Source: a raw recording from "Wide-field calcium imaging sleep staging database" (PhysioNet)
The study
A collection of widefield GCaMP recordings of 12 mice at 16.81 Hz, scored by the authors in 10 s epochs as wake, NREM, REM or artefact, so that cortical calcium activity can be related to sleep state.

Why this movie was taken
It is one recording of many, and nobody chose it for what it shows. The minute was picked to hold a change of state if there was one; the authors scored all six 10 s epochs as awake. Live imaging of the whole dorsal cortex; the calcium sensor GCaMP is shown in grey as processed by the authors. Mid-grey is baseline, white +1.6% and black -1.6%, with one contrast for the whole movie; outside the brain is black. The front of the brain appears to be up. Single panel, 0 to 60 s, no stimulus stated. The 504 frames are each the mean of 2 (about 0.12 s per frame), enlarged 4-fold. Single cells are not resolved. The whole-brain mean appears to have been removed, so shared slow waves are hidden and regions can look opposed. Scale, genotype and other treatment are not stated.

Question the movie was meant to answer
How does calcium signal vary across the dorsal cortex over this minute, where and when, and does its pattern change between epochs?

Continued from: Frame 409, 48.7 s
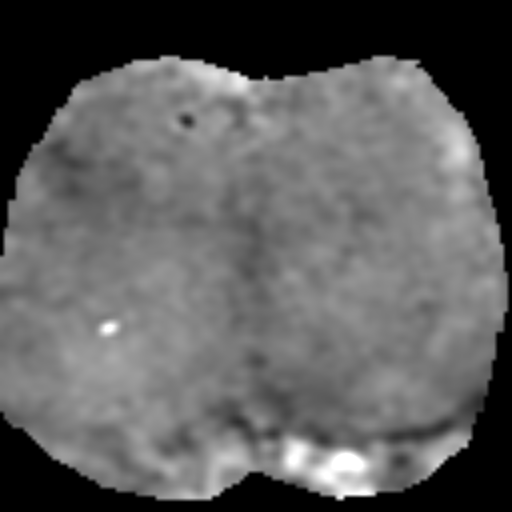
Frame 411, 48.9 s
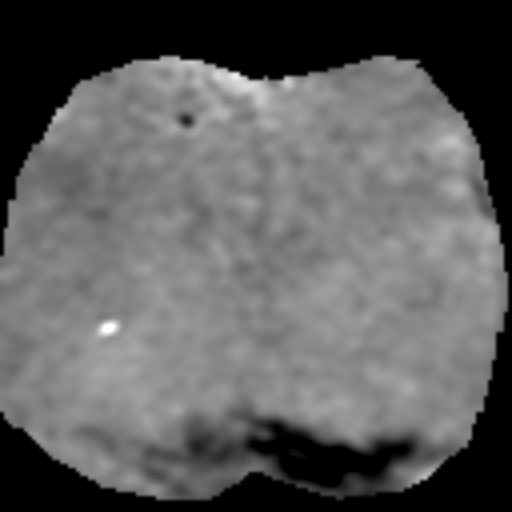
The new movement now displaces the brain or alters absorption across its posterior veins. The saturated edge right of the midline disappears by 48.8 s as patchy darkness appears along the vessels on both sides; by 48.9 s the right side is a broad, saturated dark area while the left has partly lightened. A fall of more than 3% in about 0.2 s is too fast for GCaMP to release its calcium, so visual firing cannot explain most of it. The movement near 40 s gave the same bright-then-dark order, but this time the midline does not saturate; its dark strip merely fades. The displacement or blood change therefore probably differs between movements.

The left frontolateral margin flashes at 48.8 s and dims by 48.9 s, favouring edge shift over orofacial firing at this moment. Left posterolateral cortex stays raised, at about 0.25%, through the vessel reversal. Mean removal shifts all of the cortex together, so it could not alone create this local patch; weak sensory firing remains possible. No state change is evident.

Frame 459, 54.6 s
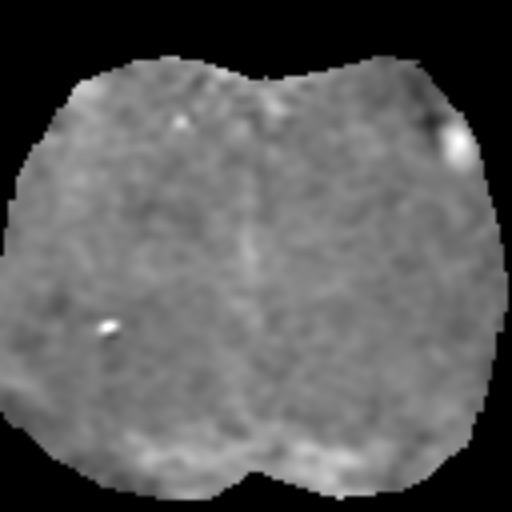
The movement ends within about a second, and the frontolateral margins answer it before the cortex falls quiet. Both brighten from 49.1 s; the left peaks near 0.5% at 49.6 s and fades over about a second and a half, as the vessels are already recovering. This delayed, paired course fits orofacial sensorimotor firing better than edge shift. Left posterolateral cortex is back to baseline by about 50 s, so any sensory firing was brief. Central cortex shows at most a faint pair around 49 s, so this movement probably recruited limb or trunk neurons weakly.

The right posterior vessels lose half their darkness by about 49.5 s, leaving a trace that fades by 51 s. Recovery this quick points more to displacement than to blood volume.

The two left-hemisphere spots change contrast between 50.8 and 53.7 s while the interior stays flat, which suits slow brain drift.

At 54.5 to 54.6 s another small disturbance begins: the right frontolateral patch saturates behind a dark spot that was already forming, the posterior band brightens on both sides and the midline strip faintly returns. Orofacial and visual firing are possible, but edge and vessel shift fit this onset better. No state change is evident.

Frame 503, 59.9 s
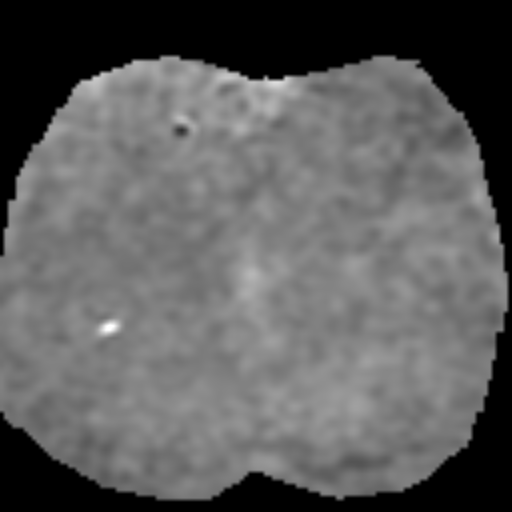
The last clear disturbance is followed by one of the strongest frontolateral responses of the minute. The left margin climbs from near baseline at 54.6 s to 1.1% by 54.9 s with a soft halo, the compact right patch saturates with it, and both are gone by 55.6 s. A matched rise and a decay over about 0.6 s, with only a weak vessel change, make orofacial sensorimotor firing probable, although both patches lie at the edge. A faint central pair appears at 54.8 to 55.0 s, perhaps from weak limb or trunk firing.

A broad band then builds on the right frontal margin alone, peaks at 56.4 s and turns dark by 58.1 to 59.0 s. This slow, unpaired course favours drift or blood volume over firing. The posterior edge turns mildly dark on the right but stays mildly bright on the left until about 59 s. The midline brightens at 56.4 to 57.3 s and shrinks to a faint central segment, which suits sinus absorption.

Right lateral cortex, probably somatosensory, brightens softly at 58.8 to 59.4 s, again without a left counterpart, so a brief sensory response is plausible. Baseline returns by 59.9 s, but in the final frame the right posterior edge brightens as the left darkens, perhaps as another jolt begins. Movement-like episodes have come and gone without a lasting change in pattern, consistent with the awake scores.

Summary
When cortical neurons fire, calcium enters and GCaMP brightens. Callosal fibres and shared inputs usually couple the hemispheres, while blood in surface veins absorbs light and distorts the signal. Here a mostly quiet cortex is interrupted by brief jolts at about 8.9, 12.6, 20.4, 27.4, 33.0, 35.9, 40.1, 48.9 and 54.6 s; those at 12.6 and 40.1 s belong to longer episodes. The mouse probably moves in each, though no behaviour was recorded here. Signals along the probable transverse sinus reverse within 0.1–0.2 s, too fast for GCaMP to release its calcium, so brain displacement or changing blood absorption explains most of them; the sagittal strip often jumps with them. Other signals are slower. Both frontolateral margins brighten for about half a second to one and a half seconds after most jolts, and occasionally without one (3.3, 5.6, 31.2 s), probably from orofacial sensorimotor firing with some edge shift. A separate right-sided band waxes and wanes over seconds and looks less neural. Soft patches on either side of the midline in central cortex appear at 14.1–17 and 41–43.3 s, and briefly at 27.6 s; they probably report limb or trunk sensorimotor firing. By 59.9 s the cortex is near baseline.

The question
The movie answers this partly. The signal varies most at the posterior vessels, midline and frontolateral margins, and least in the interior. Brief episodes punctuate quiet periods: compare the low contrast at 6.8 and 59.9 s with the vessel contrast at 14.8, 27.7 and 41.3 s. The 10–20 and 40–50 s epochs are the most variable, because each holds most of a long movement; every epoch holds at least one disturbance, and 50–60 s has the weakest vessel change. I see no lasting change in pattern between epochs, which is consistent with six awake scores but does not prove wakefulness, because mean removal would hide shared slow waves. Similar one-frame vessel jolts occur in two other minutes of this mouse, and in the one that includes a 10 s NREM epoch none falls inside it, which fits movement during wakefulness but rests on one epoch. How much variation is neural cannot be settled from these frames.

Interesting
1. The left frontolateral margin brightens within about a second of all nine jolts, by 0.9% on average against 0.2% at random times, and the compact right patch usually joins it. In other work, jaw and tongue sensorimotor cortex lies frontolaterally (PMC8285666), and chewing and licking move the brain (PMC12119086), so the same face movements may both fire these neurons and shift the vessels. Confidence is moderate, as both patches touch the edge. Face video with a calcium-insensitive fluorophore would test this.

2. After the two long movements the midline stays 0.1–0.3% below baseline while the posterior edge is mildly bright, for two to four seconds, whereas brief jolts leave no such pairing. At 44–46 s frontal cortex also brightens on both sides as right central cortex dims. Longer movements may shift venous blood volume or leave motor areas relatively active. Confidence is low to moderate. Reflectance imaging with the mean kept could separate these.

3. Right lateral cortex, probably somatosensory, brightens softly at 12–13.4, 23.5–26, 35.8–37 and 58.8–59.4 s without a clear left counterpart, twice around jolts and twice outside them. One-sided whisker or other sensory input could drive it, but noise or uneven optics could too. Confidence is low. Whisker video, sensory mapping and counting such events across recordings would test it.

